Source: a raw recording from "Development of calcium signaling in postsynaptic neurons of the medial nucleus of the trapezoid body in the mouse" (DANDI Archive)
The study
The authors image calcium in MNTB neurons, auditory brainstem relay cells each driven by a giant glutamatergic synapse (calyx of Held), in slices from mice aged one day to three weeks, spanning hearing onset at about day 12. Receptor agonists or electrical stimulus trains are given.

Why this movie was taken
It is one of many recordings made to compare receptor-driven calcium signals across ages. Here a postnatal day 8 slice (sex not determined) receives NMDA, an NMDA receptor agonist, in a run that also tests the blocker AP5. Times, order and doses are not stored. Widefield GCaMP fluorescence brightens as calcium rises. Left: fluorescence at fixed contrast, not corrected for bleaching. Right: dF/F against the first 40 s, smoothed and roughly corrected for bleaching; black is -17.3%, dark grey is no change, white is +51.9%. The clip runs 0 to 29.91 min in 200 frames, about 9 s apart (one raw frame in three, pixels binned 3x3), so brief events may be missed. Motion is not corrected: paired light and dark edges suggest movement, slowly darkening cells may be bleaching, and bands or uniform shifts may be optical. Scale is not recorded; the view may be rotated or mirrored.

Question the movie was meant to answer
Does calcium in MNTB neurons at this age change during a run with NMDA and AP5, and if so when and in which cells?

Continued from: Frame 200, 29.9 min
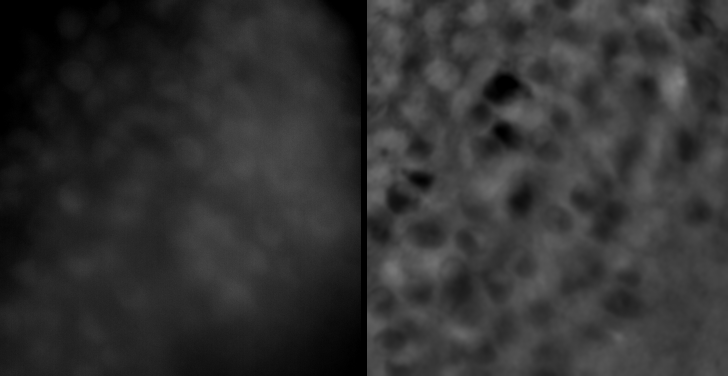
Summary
MNTB principal neurons normally receive glutamate from a calyx of Held. Applied NMDA can bypass it: calcium probably enters through NMDA receptors, and through voltage-gated channels once depolarization relieves magnesium block, until pumps, exchangers and mitochondria clear it. The neurons showed no clear rise until about 2.4 min. Calcium then rose first at the outer dense side, swept across to the sparse side in roughly 17 s, and peaked near 3.2 min at about 42% across most of the nucleus. It fell quickly at first, then slowly, nearing baseline by 15 min. A weak, diffuse rise, strongest on the dense side, began near 18.6 min, peaked near 20.4 min and was gone by about 24 min; the neurons then stayed steady to 29.9 min. Meanwhile the tissue drifted steadily and lost focus. The lasting dark patches in dF/F largely match where bright neurons lay at 0.0 min, and the bright elongated patch covers an initial dark gap, so they mainly mark displacement, not calcium.

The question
Partly answered. Calcium clearly changed: the frames from 2.6 to 3.2 min show a strong rise in most visible neurons and the tissue between them, and at 3.6 min both raw fluorescence and dF/F remain far above 0.0 min. Its timing and extent fit NMDA, but the application is unmarked; another recording from the same mouse begins to rise at the same minute, as a timed application would produce. No visible region failed to respond, and the crescent-shaped cell reached nearly the same level as its neighbours. The weak rise near 20 min has the same dense-to-sparse gradient as the start of the first, which argues against lamp flicker, but somata hardly stood out in it. It could be NMDA restrained by AP5, a smaller dose, desensitization or partly a focus change. No strong later response showed recovery, so AP5 block is neither shown nor excluded.

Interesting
1. Calcium took over ten minutes to approach baseline after a rise of under a minute; even uncorrected for bleaching, fluorescence stayed above its starting level until about 11 min. Lingering NMDA or mitochondrial calcium release could sustain it. I am confident of the slow early tail, less so later, when focus and bleaching matter. Adding AP5 during the tail, or blocking mitochondrial sodium-calcium exchange, would separate these.

2. The dense side led the first rise, its outer part peaked first, and it gained most in the second. Drug access or regional receptor differences could explain this. The order in the first response is clear; the cause is a guess. Reversing bath flow, with a dye to track arrival, would test it.

3. Somata changed outline and focus around and after the response, some appearing as rings. NMDA-driven swelling could displace neurons, and rings could reflect GCaMP excluded from nuclei, but simple drift is equally plausible, and it continued through the quiet periods. My confidence is low. Volumetric imaging with a calcium-insensitive marker, with and without NMDA, would distinguish them.

